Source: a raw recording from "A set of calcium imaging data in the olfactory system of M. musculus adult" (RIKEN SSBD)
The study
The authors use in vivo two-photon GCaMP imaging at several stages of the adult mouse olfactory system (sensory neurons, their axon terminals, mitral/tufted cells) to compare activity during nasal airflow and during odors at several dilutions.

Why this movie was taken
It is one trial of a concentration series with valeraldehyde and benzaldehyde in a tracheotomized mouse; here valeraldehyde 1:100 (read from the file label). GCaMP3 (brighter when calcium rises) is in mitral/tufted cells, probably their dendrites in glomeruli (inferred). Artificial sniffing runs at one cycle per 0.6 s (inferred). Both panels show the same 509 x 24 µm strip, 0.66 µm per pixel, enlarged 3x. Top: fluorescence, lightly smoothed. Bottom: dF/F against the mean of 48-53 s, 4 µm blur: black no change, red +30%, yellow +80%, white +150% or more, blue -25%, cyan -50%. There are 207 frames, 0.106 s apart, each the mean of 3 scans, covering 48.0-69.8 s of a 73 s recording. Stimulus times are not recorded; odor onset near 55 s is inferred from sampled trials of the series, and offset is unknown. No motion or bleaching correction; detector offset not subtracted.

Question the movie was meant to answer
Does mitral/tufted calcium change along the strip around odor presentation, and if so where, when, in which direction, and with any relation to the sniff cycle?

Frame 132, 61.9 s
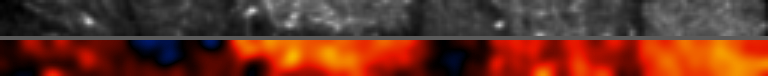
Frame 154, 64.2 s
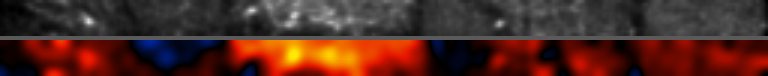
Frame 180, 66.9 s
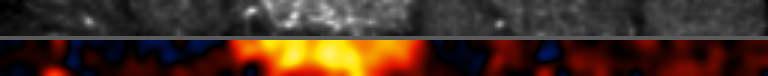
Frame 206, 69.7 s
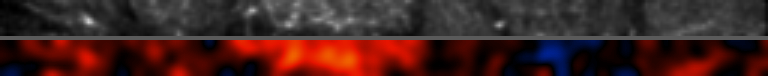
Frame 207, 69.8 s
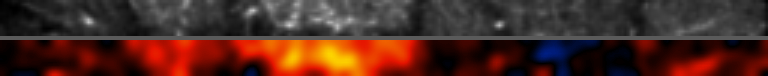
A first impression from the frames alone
A glomerulus silenced under strong odor regains sniff-timed drive about ten seconds later, growing with each sniff. Seen: the territory exceeds +150% in its core, is only weakly up by 57.8 s, is partly 5-10% below baseline for about nine seconds, then pulses at about +4, +9, +20 and +24% from 67.5 to 69.3 s, with a new rise at 69.8 s. The pulses peak with the neighbour's, and the neighbour's own pulses are declining, so the drive reaching the two glomeruli moves in opposite directions. Noted from another trial of this mouse: at 1:8100 it pulses throughout the odor. Inference: as residual odor falls it may re-enter the range that sensitive sensory neurons can follow (recovery from spike failure or adaptation), or inhibition may lift. The recording ends while the recovery is still growing, so its final size and duration are unknown.

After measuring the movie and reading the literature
Silenced smell unit restarts after strong odor
In one of five trials in one mouse, a smell-processing unit in the brain responded strongly to a concentrated odor, fell silent for about nine seconds, then began pulsing again with each artificial sniff; the cause is untested.

Tests that could decide the cause could not be run: no sensory-terminal recording, odor monitor, inhibition block or intermediate valeraldehyde dose was available. And the count is against a general rule: of five glomerulus-trial cases silenced by strong odor, one restarted before the clip ended.

What is seen is firm. Mitral and tufted cells relay smell from glomeruli, each fed by one type of sensory neuron. At valeraldehyde 1:100 the first glomerulus fires hard, collapses by about 59 s and stays at or slightly below baseline until 67.4 s. It then rejoins the sniff rhythm, with colour-panel peaks of +3, +9, +22 and +25% and rising troughs. Growth is clear over three steps and then flattens. The sniff-frequency amplitude is three times the largest in this trial's quiet windows, and 0 of 4 other movies show such a return.

It is not optical. Its absolute pulse rises sevenfold while the gap beside it barely changes, it reproduces the glomerulus's own onset pattern, and registration hardly moves across the event. Averaging and the fixed baseline cannot create it; the excerpt does hide how it ends.

Silencing depends on dose in all five trials: the glomerulus keeps pulsing in two dilute trials, fades at benzaldehyde 1:900 and is silenced at 1:100 of both odors. That fits published spike failure and adaptation at high dose, or inhibition. Because the neighbour keeps pulsing long after the inferred offset, recovery under lingering odor is my best guess, at about 55%. It is an inference.

One result narrows the first reader's idea. In two of two dilute trials this glomerulus pulses about 200 degrees away from its neighbour; the late pulses coincide with it (bootstrap 95% within 8 degrees). So it has not simply re-entered its dilute-odor regime. More widely in this field, 13 of 14 pulsing glomerulus-trials after odor share a phase of 150-250 degrees, against 3 of 19 during odor. One glomerulus at valeraldehyde 1:8100 breaks the pattern, another merely keeps its pre-odor phase, many pulses are small, and the reference is a tissue signal, not a sniff trace. Airflow-driven firing is therefore a live rival.

A streak in the fifth glomerulus brightens at the same time, so a shared event is possible.

The nearest paper I opened describes dose-dependent adaptation of input to these cells (PMC8059884). What is left as new is a single within-trial restart after silence, at the neighbour's phase. The likely source, Iwata and colleagues 2017, could not be read and may plot this trace. Claims are limited to one mouse, one strip and five trials.

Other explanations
1. Lifting of inhibition without sensory-neuron failure (about 22%). For: G4 and G5 fall towards baseline just before the return; weak sub-baseline signal in G1. Against: G2 hardly changes at 67 s. Cannot be separated here.
2. Return or sensitisation of airflow-driven firing rather than residual odor (about 15%). For: post-odor pulses share one phase. With amplitude at least 4%, 13 of 14 glomerulus-trials at 62.5-67.3 s and 12 of 13 at 67.4-69.9 s lie at 150-250 degrees (resultant 0.83 and 0.81), against 3 of 19 during odor (resultant 0.21); this is the pre-odor phase of G2, 186-195 degrees. Against: before odor only 2 of 8 modulated cases have that phase, G1's own weak baseline modulation is at 27-43 degrees, and the late pulses are about four times larger.
3. Spontaneous or unrecorded bulb-wide event (about 6%). For: a thin streak in G5 brightens from about +20 to +70% at 68-70 s, and G3 rises about 5%. Against: G1's pulses are locked to sniffs.
4. Motion, focus, bleaching, scatter or display (about 2%). Against: checks. For: slow shifts of up to 2.4 displayed px elsewhere in the strip, and G1 fine contrast rises 0.141 to 0.208, which activity would also cause.

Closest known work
Nearest opened: PMC8059884 (passages read). Glutamate input to mitral/tufted dendrites changes from inhalation-locked at low dose to strongly adapting at higher dose, matched by postsynaptic calcium. Same: dose-dependent loss of sniff-locked drive. Left as new: a silenced glomerulus resuming sniff-locked pulses seconds after the odor, seen once.
- PMC8369031 (review, passages read): reports Ghatpande and Reisert 2011, sensory-neuron spiking attenuating and disappearing at higher concentration or rate; cites Lecoq 2009. Same: proposed mechanism. Differs: no late restart in those passages. The originals PMC3098702 and PMC6666444 could not be opened.
- PMC4585128 (passages read): habituation after 30 s of odor recovers over minutes and is judged peripheral; tested with new odor pulses.
- PMC11908152 (passages read): sensitive mitral/tufted glomeruli lose output at high dose, explained by inhibition; no recovery course in passages read.
- PMC8474650 (passages read): bulb output adapts more than input; recovery time left open.
- PMC6397952 (passages read): mitral/tufted cells can signal concentration decreases within a sniff.
- PMC5890244 (passages read): sister mitral/tufted responses vary with dose; analysis limited to first sniff.
- PMC7378796 (passages read): sniff-locking of bulb neurons; cites Iwata 2017. PMC10957668 was opened and gave nothing relevant to recovery.

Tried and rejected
Could the processing have made it? There is no depth projection. Averaging 3 scans leaves 5.6 samples per 0.6-s cycle, enough to resolve the pulses but blurring their shape, and the same averaging shows no such pulses in quiet windows. The dF/F baseline is fixed, so it cannot create growth. Excerpting matters: the clip stops at 69.8 of 73 s, so growth, plateau or decay is unknown, and later returns in the 4 non-returning cases could be missed.
Rejected as causes: repeated frames (0), saturation (0.03%), sideways drift and focus, bleed-through, ventilation motion (far-left amplitude steady near 11%). The quiet-window measure was validated by finding 28-37% pulses during dilute odor.
Against my reading: 4 of 5 silenced cases do not return; G1 stays silent after benzaldehyde 1:100 and 1:900 while other glomeruli pulse; phase mismatch with dilute odor; G4 in valeraldehyde 1:8100 breaks the common post-odor phase (342-350 degrees); valeraldehyde 1:8100 G2 keeps its pre-odor phase, so it adds no independent support; the phase reference is a tissue signal that may include motion, and its phase during odor could move, exaggerating in-odor spread; many post-odor pulses are only 4-9% and may include motion; the G5 streak is unexplained. The last literature search was refused at the limit.

